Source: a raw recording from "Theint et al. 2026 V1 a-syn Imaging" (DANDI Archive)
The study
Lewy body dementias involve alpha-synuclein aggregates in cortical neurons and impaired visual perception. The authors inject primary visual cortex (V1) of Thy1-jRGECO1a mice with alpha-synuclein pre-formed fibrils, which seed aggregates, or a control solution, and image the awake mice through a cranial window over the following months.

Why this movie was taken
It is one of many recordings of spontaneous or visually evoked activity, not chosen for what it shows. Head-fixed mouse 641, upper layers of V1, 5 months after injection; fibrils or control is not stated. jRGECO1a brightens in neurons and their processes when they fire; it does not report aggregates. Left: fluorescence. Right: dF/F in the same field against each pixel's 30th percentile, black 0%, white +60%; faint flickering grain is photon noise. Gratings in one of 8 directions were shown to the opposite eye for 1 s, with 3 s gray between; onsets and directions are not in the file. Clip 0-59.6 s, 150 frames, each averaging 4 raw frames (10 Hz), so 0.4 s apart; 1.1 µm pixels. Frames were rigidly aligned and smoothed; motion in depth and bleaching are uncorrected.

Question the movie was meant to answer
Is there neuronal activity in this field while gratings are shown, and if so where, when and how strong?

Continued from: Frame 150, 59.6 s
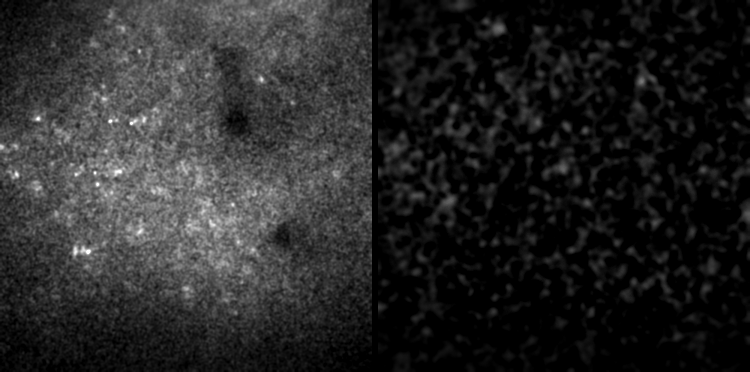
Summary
Upper V1 worked here as a sparse network paced by the gratings. When its neurons spike, calcium enters, binds jRGECO1a and brightens cell bodies or processes for up to about a second. Small groups fired at 1.6, 5.6, 9.2-9.6, 13.2-13.6, 17.2-17.6, 21.6 and 25.2-26.0 s, the 13.2 s group being the largest, and the same phase recurred, weakly or strongly, to 57.2-58.0 s. A site at the upper edge rose in all 15 cycles, about 4.0 s apart; others, such as the source beside the upper gap (13.2, 25.6, 45.2, 57.6 s), joined in some. A second set fired about half a cycle away, for example at 31.6-32.4 and 40.0 s. Members ended at different times, as staggered spiking and calcium clearance predict.

The neuropil, probably dendrites and axons, swung by about 5% with the same rhythm, usually falling as the first set fired and recovering afterwards; the deepest lows were at 22.8, 50.4 and 58.4 s. The stored-fluorescence puncta did not follow, so dimmer excitation or a large depth shift is unlikely. A slow 7% fall across the clip, perhaps bleaching, makes late samples look quieter in dF/F. The clip ended with neuropil recovering and no strong source.

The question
Largely answered. Neuronal activity is present: compact sources rise in dF/F and in fluorescence and decay within about a second. They lie mainly in the centre, beside and between the vessel-like gaps and at the upper edge. The strongest exceed the +60% display limit, reaching 80-100% above their own baseline; the neuropil changes by a few per cent, at most about 15%.

Visual drive is strongly supported. Field brightness has its largest component at the 4 s grating period, and about 200 small spots keep that rhythm, roughly three times as many as at neighbouring periods. Two recordings of this mouse without gratings, made 1 and 3 months after injection, show no excess at that period, while recordings of other mice viewing gratings do. Onsets and directions are missing, so response delay, the sign of the neuropil change and tuning cannot be given. The effect of fibrils cannot be judged.

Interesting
1. Bright puncta persist on one side of the field, mostly without dF/F changes. They could be lysosomal jRGECO1a, known from these lines [PMC6181368], or lipofuscin. Persistence is clear; identity is uncertain. Test with emission spectra in indicator-free littermates, then LAMP1 and phospho-synuclein staining.

2. The upper-edge site responds in every cycle, while most sites respond in some. It could be a broadly tuned cell or several processes with different preferences. Repetition is secure; tuning is not. Around the lower gap, at least four structures 8-24 µm apart fire separately (1.6, 12.4, 14.8 and 42.8 s), so nearby bursts are not one busy cell. Test with logged directions and sparse labelling.

3. The neuropil falls while one set of sites fires and is high with the other. This could be suppression during the grating, or onset and offset responses in different neurons; neuropil in mouse V1 is known to respond to gratings reliably [PMC5519560]. The two-phase rhythm is secure, its meaning a guess. Test with stimulus timestamps, varied grating durations, a calcium-independent second label, and pupil and running records.

